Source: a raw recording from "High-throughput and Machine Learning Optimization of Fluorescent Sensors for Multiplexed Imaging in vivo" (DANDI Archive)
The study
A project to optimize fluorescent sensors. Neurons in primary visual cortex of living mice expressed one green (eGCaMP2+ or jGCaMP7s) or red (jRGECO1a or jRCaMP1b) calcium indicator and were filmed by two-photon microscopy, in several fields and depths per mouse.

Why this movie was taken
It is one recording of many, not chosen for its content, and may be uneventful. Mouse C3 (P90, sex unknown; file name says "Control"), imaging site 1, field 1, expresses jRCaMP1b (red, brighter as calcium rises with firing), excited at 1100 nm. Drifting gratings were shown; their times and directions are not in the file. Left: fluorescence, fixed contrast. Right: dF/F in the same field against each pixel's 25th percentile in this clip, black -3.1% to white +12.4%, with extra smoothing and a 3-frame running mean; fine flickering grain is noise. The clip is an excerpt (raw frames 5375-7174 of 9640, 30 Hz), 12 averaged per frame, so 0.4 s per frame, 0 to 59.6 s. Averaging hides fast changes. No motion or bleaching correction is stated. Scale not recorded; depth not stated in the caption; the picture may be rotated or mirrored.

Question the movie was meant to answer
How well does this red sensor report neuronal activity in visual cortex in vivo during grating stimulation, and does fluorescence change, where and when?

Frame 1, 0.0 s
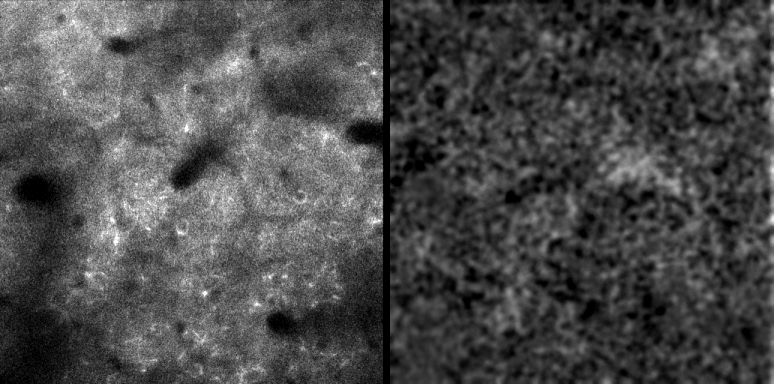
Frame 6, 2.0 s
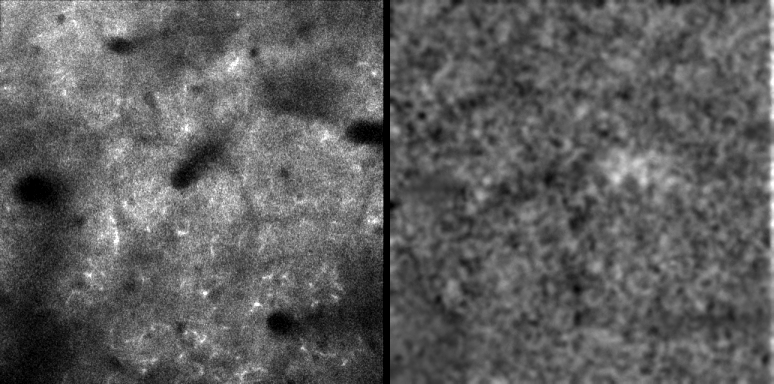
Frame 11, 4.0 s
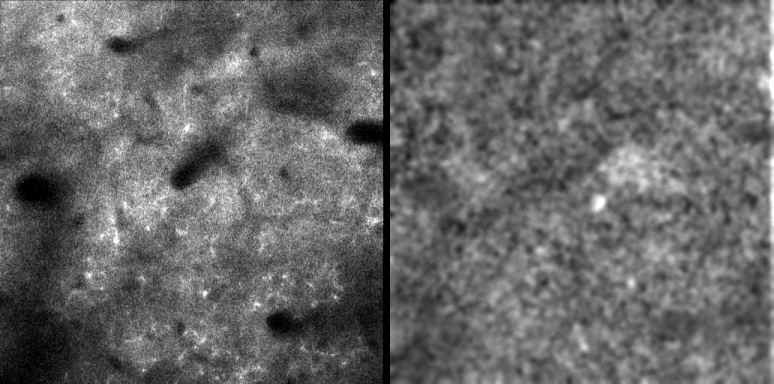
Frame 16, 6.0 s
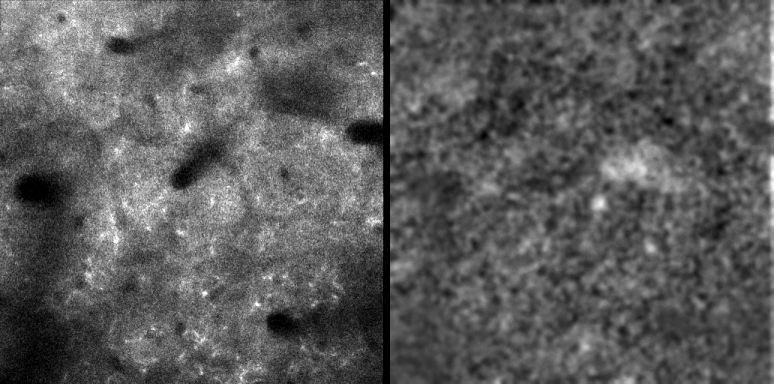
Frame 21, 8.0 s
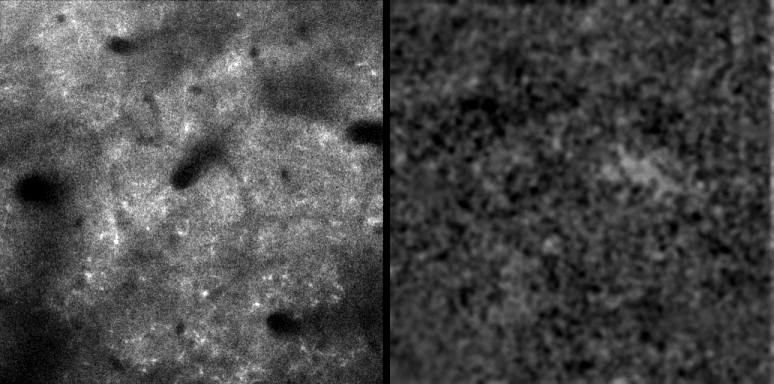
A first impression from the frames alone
A neuropil patch goes from the most raised to one of the most depressed areas, with the switch near 34 s. Seen: the patch is raised through waves 1-4 and between most of them, is strongest near 27 s, and loses its excess between about 33.6 and 35.2 s. The same area is then darker than its surroundings in waves 5-7 and very dark at 56 s. The kymograph shows the step at one fixed location. Inference: waves 1-4 and 5-8 would be opposite half-circles of direction in an ordered eight-direction sequence, so one possibility is direction-biased local input with a 64 s cycle. The raised signal during gaps argues against a purely stimulus-locked response and leaves a slow local state, a glial or vascular change, or slow tissue movement.

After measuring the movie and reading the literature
A patch beside a vessel dims abruptly
In one recording of mouse visual cortex, a patch of tissue beside a blood vessel became about 5% dimmer within a second or two at around 34 seconds and stayed dim, but the recording cannot tell whether blood, tissue movement or local calcium changed.

The cause of this event is untested, and the test I relied on first did not hold.

What is seen is solid but single: one patch, one step, in 1 of 6 movies. Tissue just right of the oblique vessel is brighter than its surroundings for about half a minute and then about 5% dimmer, in the fluorescence panel and after registration; the same shape elsewhere varies with an SD of 0.35%. The fitted step is centred at 33.5±0.3 s. It is raised in 4 of 4 early waves and lowered in 3 of 3 later ones, with interruptions early on. A mirror patch left of the vessel brightens 2.4% and a faint streak runs right.

Averaging 12 raw frames limits timing to 0.4 s but cannot make a lasting local step. The clip's 25th-percentile baseline sets where zero lies in the dF/F panel, and the excerpt hides whether the step recurs.

Fine contrast in the patch falls about twice as much as brightness, unlike the field-wide waves. That suggested blurring by something in the light path. The control spoiled it: ordinary local signals reach the same ratio in 40 of 120 masks in this movie and in 57 to 96 of 120 in each other movie, and cell-sized calcium events exceed it. Contrast therefore cannot choose between light path and calcium.

What remains for a vessel or other light-path change is the arrangement around the vessel, the persistence in gaps and the roughly uniform relative change. Against it, a dark hole at the edge is spared, the visible vessel keeps its width, wave gain drops from 1.26 to 0.87, and fine structure changes slightly. I put light-path change at 45%, persistent calcium at 25%, local movement at 15% and direction bias at 10%.

The direction account gains from three spots that each respond about 32 s apart, suggesting an ordered sequence, but the offset stays in the gaps and a 64 s cycle exceeds the clip.

No source paper was found. The nearest known paper opened describes hemodynamic occlusion in two-photon imaging, including a putative vessel shadow. An abrupt lasting step with a mirror patch was not met in the passages read. I file it as a possible new case of that confound, because that is the likeliest reading and not because it is shown. The full 321 s recording, a depth stack and a calcium-insensitive red label would decide.

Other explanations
1. Persistent local calcium state in neuropil or glia, about 25%. For: abrupt, confined step; dark hole spared; wave gain changes; contrast-to-brightness ratio typical of ordinary local signals. Against: mirror patch and streak arranged around the vessel; roughly uniform dF/F (weak, since unresolved neuropil may also be uniform).
2. Direction-biased neuropil with a 64 s cycle, about 10%. For: 3 of 3 bright spots measured (chosen by eye) respond about 32 s apart (A 18.8-22.4 and 50.4-55.2 s; B 18.4-23.2 and 50.8-54.0 s; C 2.8-7.2 and 34-36.4 s), which suggests an ordered eight-direction sequence; the final drop meets wave 5; gain changes; last frame rises. Against: both states persist in gaps; needs a half-circle preference although waves four apart would share orientation. Untested within 59.6 s.
3. Local tissue movement, including depth, about 15%. For: slightly altered fine structure. Against: in-plane displacement 0.08 px, inside the field's 95th percentile of 0.15 px; whole-field contrast changes only 0.9%. Local depth shift is untested.
4. Display, bleaching, saturation or registration, about 3%. Unassigned, about 2%.

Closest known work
Nearest: PMC12119086 (opened, passages and one 12,000-character section), hemodynamic occlusion in two-photon imaging of mouse cortex with inert GFP. Same: few-percent, heterogeneous fluorescence changes in V1 that are not neural activity; the caption of Figure 4-figure supplement 3A describes a putative blood vessel shadow on the imaging plane (figure not seen). Differs: green inert protein, averages at locomotion or stimulus onset. Left as new, in the passages read: an abrupt lasting step with a mirror patch, in one red-sensor recording whose cause is unknown. It cites Shen et al. 2012 (not opened) for arteriole dilation dimming underlying neurons.
PMC5519560 (opened, passages): V1 neuropil patches carry direction information; noise correlations fall only about 11% over 200 um. Nothing found about a persistent local offset.
PMC4846379 (opened, passages): jRCaMP1b in V1 with eight-direction gratings; no such patch in the passages read.

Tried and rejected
Contrast-to-brightness ratio as proof of an optical cause: rejected after its control, although it first looked decisive against the field-wide waves. Rigid registration: the step survives. Local displacement map: no distinctive flow at the patch. Width of the visible oblique vessel: only 0.3 px change. Additive light account of the field-wide waves: wave size scales roughly with brightness. Right-edge strip: different timing, likely a border effect. Lag between patch and mirror patch: none resolved.

